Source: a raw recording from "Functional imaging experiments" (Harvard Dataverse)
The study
27 tethered flies, each with one mushroom body output neuron type labelled (MBON03, MBON04 or MBON22), were imaged by two-photon microscopy in five 5-minute trials: alone, before, during, and 1 h and 2 h after a second fly entered the arena. Housing labels are inferred from file names.

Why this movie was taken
It is trial 5 of 5 for one group-housed (inferred) adult female Drosophila, head-fixed on an air-supported ball, with the second fly still present after 2 h. The fly's own alone trial is the control. MBON22 (MBON-calyx) neurites express GCaMP6s and tdTomato. Three panels show one field: top, GCaMP6s (green, calcium); middle, GCaMP6s dF/F, black (0 or less) through purple and orange to pale yellow (1.5 or more), F0 being each pixel's 20th percentile; bottom, tdTomato (magenta, calcium-insensitive). Single plane, 0.386 µm/pixel, orientation unknown; 300 frames, 1.00 s apart, each the mean of 8 raw frames, 0 to 300.6 s from scan start. There is no timed stimulus; walking and encounters are not shown. Frames are rigidly aligned on tdTomato and smoothed, with edges filled by reflection. Focal drift, deformation and bleaching are uncorrected, so changes shared with tdTomato may not be calcium. The authors excluded the first minute because laser-scanning onset appeared to affect fluorescence.

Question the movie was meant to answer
Does the GCaMP6s signal in MBON22 neurites change during this trial, where and when, and does tdTomato change with it?

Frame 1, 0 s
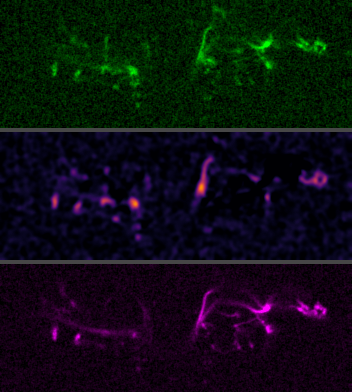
MBON22, the MBON-calyx output neuron, is thought to collect Kenyon cell input in the mushroom body calyx, where odour information arrives, and to carry it to other brain regions. When its neurites are excited, calcium enters and GCaMP6s brightens over roughly a second; tdTomato fills the same neurites without sensing calcium. The experiment asks whether calcium signalling here differs after two hours with another fly, compared with this fly's time alone.

The plane cuts two groups of neurites that look separate at this depth, probably one per hemisphere, though the orientation is unknown. One group has a thick process, branching fibres and a looped cluster that could be swellings; the other has a thin fibre and scattered spots. In other work, MBON22's dendrites lie in the calyx, pedunculus and lateral horn, and its terminals reach the crepine on both sides (PMC4273437). From one plane I cannot assign these neurites to either.

At this first moment GCaMP6s stands above its own low level unevenly: most in the thick process, and also in the looped cluster and the spots of the other group. The branch node beside the looped cluster, bright in tdTomato, sits near or below baseline. Calcium may therefore be higher in some neurites than others, but a single frame cannot establish activity: laser onset, a different focal depth or later bleaching could each raise these values. Whether tdTomato falls in parallel will be the test.

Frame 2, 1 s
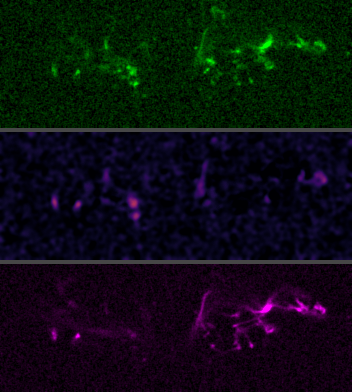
The brain has most likely shifted in depth relative to the imaging plane, so the same MBON22 arbor is being cut at a different level; this is not good evidence that calcium fell. In the thick process GCaMP6s drops sharply within a second, but tdTomato dims there too, as it does along the thin fibre of the other group. Meanwhile tdTomato reveals fine branches with rounded tips below the branch node, and a link from the node to the looped cluster. Neurites cannot grow that fast, and a calcium change would leave tdTomato unaltered. Movement of the fly or its brain is a plausible cause, though walking is not shown.

Two compact spots in the other group stay above baseline in GCaMP6s and remain visible in tdTomato. Near the fibre's end, a second GCaMP6s spot appears with little tdTomato; it could be calcium or a newly sampled structure. The uneven signal at 0 s therefore probably owed much to depth.

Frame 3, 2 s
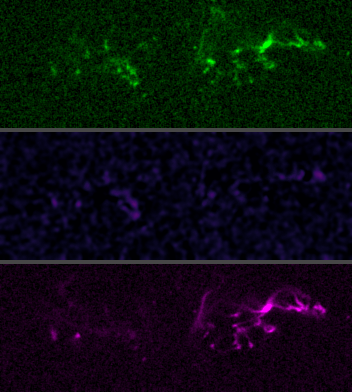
MBON22's neurites are still being re-cut as the brain moves further the same way in depth, and I see no sign of a calcium response. GCaMP6s sinks to near its own low level in most of the arbor, but tdTomato fades alongside it in the thick process, the other group's thin fibre and that group's two compact spots. In the same second, tdTomato picks out a fine fibre arching from the branch node over to the looped cluster, so new branches are entering the plane as others leave.

Near the thin fibre's end, the bright pair of GCaMP6s spots gives way to a weak cluster of small puncta with almost no tdTomato. The earlier spots therefore look more like passing structures than a local calcium rise, though calcium is not excluded. The looped cluster loses GCaMP6s while its tdTomato stays fairly strong but changes shape, so a small calcium fall there is possible but cannot be separated from the shift.

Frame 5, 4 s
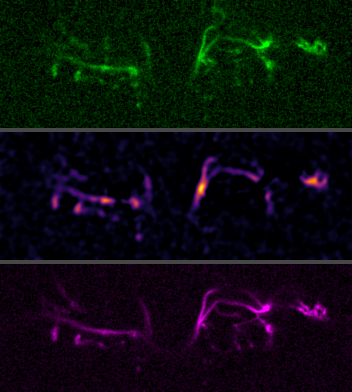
The brain has swung back toward its starting depth, so the MBON22 arbor is cut again at roughly the level of 0 s. It lingered near one extreme from 2 to 3 s, then crossed within the next second. This is an out-and-back movement rather than steady drift, perhaps driven by the fly's muscles.

GCaMP6s rises in the thick process, the other group's thin fibre and the looped cluster, but tdTomato returns in all three. Meanwhile the fine branches below the node fade and the node's link to the cluster leaves the plane. The thick process now visibly forks, with one fibre arching to the branch node, so these are probably parts of one arbor.

A small part of the gain is not shared. Across the tdTomato-bright arbor, GCaMP6s has risen about a tenth more than tdTomato since 1 to 3 s. That could be a slight calcium rise, but it appears across the arbor seconds after scanning began, when laser onset is a strong alternative. At the thin fibre's end GCaMP6s is strong where tdTomato is weak, so extra calcium there is possible but unproven.

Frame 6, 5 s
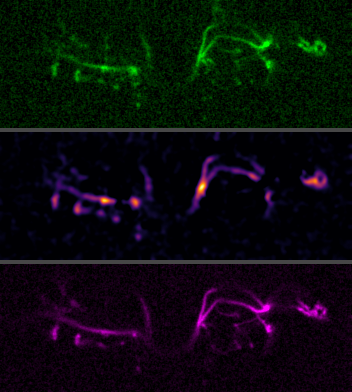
The brain held nearly the same depth for this second, so MBON22's arbor is cut at almost the same level, and with movement quiet I see no clear calcium event. GCaMP6s stays above its low level in the thick process, the looped cluster and the other group's fibre. The slight gains at the bead along that fibre, at its end and in the small spots beneath are no larger than flicker. tdTomato is also nearly unchanged, though the beads beneath shift slightly in shape.

The spot at the fibre's end remains strong in GCaMP6s and weak in tdTomato, so it is not a momentary flash. It could hold steadily higher calcium, or simply a different ratio of the two proteins. The branch node is bright in both proteins yet near baseline in dF/F, probably because it stays in the plane through most of the trial. Such differences between neurites therefore do not by themselves map activity.

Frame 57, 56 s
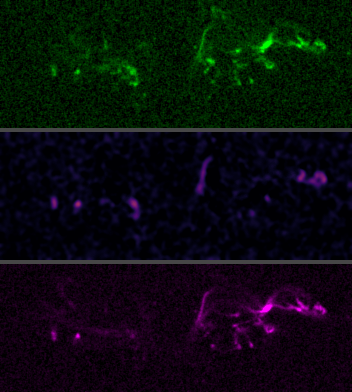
MBON22's arbor shows no clear calcium event over these 51 seconds; the brain swings in depth and back roughly every 5 s, so this is a rhythm. The swings went furthest toward the thick process and long fibres at 13 and 42 s, where both proteins brightened together. At 52 s the arbor was cut almost as at 5 s, and GCaMP6s in the thick process, looped cluster and other group's fibre came back at similar or slightly lower values. tdTomato was lower by at least as much, so imperfect refocusing explains the loss.

At 51 s, GCaMP6s and tdTomato together revealed a U-shaped fibre joining the two groups. It is probably a midline-crossing neurite, as expected of a cell whose terminals reach both hemispheres (PMC4273437), though two cells running together would look alike. Both groups fit within a field 136 µm wide, so they are probably near the midline and more likely terminals than calyx dendrites.

By 56 s the plane has left that fibre. The thick process and thin fibre dim in both proteins, while tdTomato shows round-tipped twigs and the node's link to the cluster. GCaMP6s-rich, tdTomato-poor puncta reappear near the thin fibre's end, favouring a lasting structure with an unusual protein ratio over a brief calcium rise.

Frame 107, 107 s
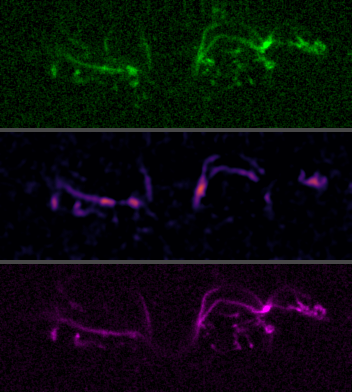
MBON22's arbor again shows no clear calcium event; the brain kept swinging in depth about every 5 to 6 s and has stopped at a level close to that of 4 to 5 s. At 82, 89 and 100 s the swing reached the thick process and long fibres, and at 100 s GCaMP6s and tdTomato both lit the U-shaped fibre between the groups. From 102 to 104 s the brain moved the other way, until those fibres had faded and the link between node and looped cluster opened into a ring. It crossed back by 106 s. High dF/F at each extreme probably marks neurites seldom in the plane, since tdTomato brightened in the same structures.

The average level has also moved toward the ring: compared with the preceding 50 s, tdTomato is typically about a quarter lower in the thick process and nearly half higher at the ring's lower edge. Around 96 to 97 s GCaMP6s ran some 10 to 15% low for its tdTomato, too brief and small to call a calcium fall.

The GCaMP6s-rich puncta near the thin fibre's end, nearly lacking tdTomato, have persisted. With the similar hazy patch above the thick process, they could be autofluorescent tissue rather than MBON22.

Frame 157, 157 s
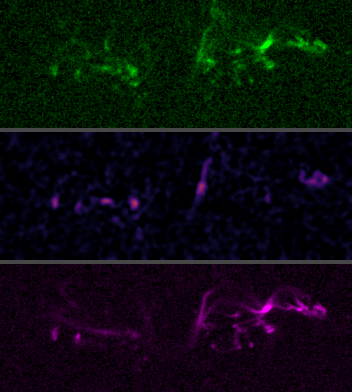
MBON22 still shows no clear calcium event; what has changed is mostly which parts of the arbor are being cut. The furthest swings came at 127 and 133 s, when the thick process, the arch and the other group's long fibre filled in both proteins. At 133 s the U-shaped fibre again ran unbroken between the two groups, supporting a neurite that crosses the midline. At 157 s the arch and long fibre are weaker than at 107 s in both proteins, while tdTomato in the twigs near the node holds up. A shallower return at 153 s brought back the thick process but little of the arch. The average level has moved a little further toward the ring since the preceding 50 s, on top of the swings.

At 155 to 156 s the ring beside the node and the twigs rose in GCaMP6s, again with stronger tdTomato. In the other group, the GCaMP6s-rich puncta resolved into a small branching tree almost without tdTomato. That shape makes scattered autofluorescent spots less likely; a tdTomato-poor neurite fits better, though autofluorescent trachea also branch. Because it faded as the plane returned at 157 s, its brightening is not evidence of calcium entry.

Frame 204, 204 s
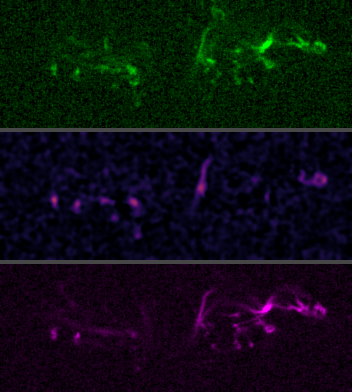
MBON22 shows no clear calcium event over these 47 seconds. At 204 s the brain has returned to nearly its 157 s depth, and GCaMP6s in the thick process and along the other group's beads is about as far above its low level as before. With tdTomato also similar, this argues against a large slow change in calcium or heavy bleaching, though a small change could hide in the imperfect match. The looped cluster now reads as a hook and a ring, and a spot below the long fibre's end shows in both proteins, so the cut differs slightly.

Between these times the swings continued about every 5 to 6 s. Those at 164, 169 and 195 s reached the thick process, arch and long fibre in both proteins. The ring beside the node was strong in GCaMP6s at 199 s and weaker at 203 s, but tdTomato also filled it less the second time. The tdTomato-poor tree weakened too, so a shallower swing explains both. The average level hardly changed, so its earlier shift toward the ring has paused rather than reversed to the starting depth.

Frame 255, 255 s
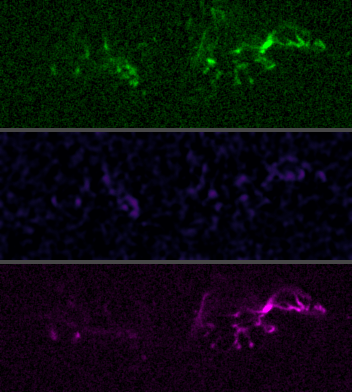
MBON22 again shows no clear calcium event; the striking change is the furthest swing of the brain so far. At 215 s, within one second, the node and twigs almost left the plane and the U-shaped fibre filled from one group to the other in both GCaMP6s and tdTomato. By 216 s the usual cut had returned. Such a brief, shared change is movement, and it shows the midline connection more completely than before.

The low GCaMP6s at 255 s most likely reflects a cut between the two extremes, not a silenced neuron. The thick process and long fibre have dimmed in tdTomato too, while the twigs remain clear. Near the 204 s depth, at 250 to 251 s, GCaMP6s in the thick process, beads and looped cluster was similar or slightly higher, so I see no sustained loss of calcium signal or heavy bleaching.

From 252 to 254 s the ring beside the node and the twigs rose in GCaMP6s, most strongly at the ring's lower edge, and tdTomato rose there in nearly the same proportion. That leaves little room for added calcium. The tdTomato-poor tree reappeared at this same extreme, supporting a fixed structure over repeated local calcium entry.

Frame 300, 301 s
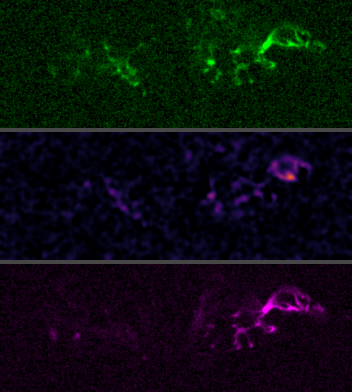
MBON22 ends the trial without a calcium event that can be separated from brain movement. At 296 to 297 s the arbor was cut almost as at 255 s, and GCaMP6s was again low, at most slightly higher around the ring beside the node, so calcium shows no large sustained change over those 41 seconds. Within a second the thick process and the other group's long fibre rose in both proteins, but less than in earlier swings. By 299 to 300 s the brain had crossed to the other extreme. The swings are smaller in these last 45 s and centred nearer the ring, so the thick process and long fibre seldom return.

At that extreme the ring, especially its lower edge, and the twigs brightened in GCaMP6s as tdTomato filled them too, and the tdTomato-poor tree sharpened again. By 301 s the ring and twigs are weakening as the plane starts back.

The ring's gain is nearly the same in the two proteins, so it is no evidence of calcium entry. Over the last 20 s GCaMP6s sits about 5% higher for its tdTomato across the arbor, which bleaching at different rates could also produce. Any effect of the second fly needs depth-matched comparison with the alone trial.

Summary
MBON22 is thought to collect Kenyon cell input in the calyx, and calcium entry during excitation would brighten GCaMP6s but not tdTomato. Here the main change is the depth at which its arbor is cut. The brain swings out and back about every 5 s from the start: at one extreme the thick process and long fibres fill, at the other the node's ring and twigs. tdTomato follows GCaMP6s almost perfectly in these structures (correlations about 0.96 to 0.99).

The swing is about as large before 90 s as after. The ring pulses look weak early only because the average cut then lies nearer the thick process; it moves toward the ring during the trial. The ring's quiet spell near 213 to 221 s contains the furthest excursion, at 215 s, when the midline fibre filled the plane for one second. Swings shrink after 255 s.

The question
GCaMP6s clearly changes, in the thick process and long fibres at one extreme and in the ring and twigs at the other, and tdTomato changes with it in nearly the same proportion, including in the ring. Comparing moments at matched depth, I found no separable calcium event. A 15% arbor-wide rise lasting 5 s would have stood out; a 10% rise would often be missed, and events confined to one branch could hide. Two small departures remain: GCaMP6s is about 10 to 15% low for its tdTomato at 1 to 3 s, which laser onset could explain, and about 5% high in the last 20 s, where unequal bleaching is possible. In this fly's alone trial the same comparison shows slow changes reaching about a third, so MBON22 is no more variable here; but the cut differs, and one fly cannot show a social effect.

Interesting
1. The swing suggests that the brain is moved by a rhythmic body muscle, perhaps of the foregut or proboscis. I am confident of the rhythm but not of its source. Alone, the movement was smaller and slower, near 8 s, so it does not need a second fly. Volumetric imaging with proboscis and abdomen video would test the source.

2. Branching, tdTomato-poor structures lie on both sides of the midline, with four to five times the GCaMP6s-to-tdTomato ratio of the main arbor, and they recur in all five trials. Their matching positions favour labelled neurites, perhaps of a different cell, over trachea, but I am not sure. Imaging flies without GCaMP6s, and staining for both proteins, would test this.

3. A U-shaped fibre joined the two groups at 51, 100, 133 and 215 s, with about the same protein ratio as the fibres on either side. This fits one MBON22 crossing the midline; in other work its terminals reach the crepine on both sides (PMC4273437). The arbors here are therefore probably terminals, though two cells running together would look alike. Single-cell labelling would settle it.

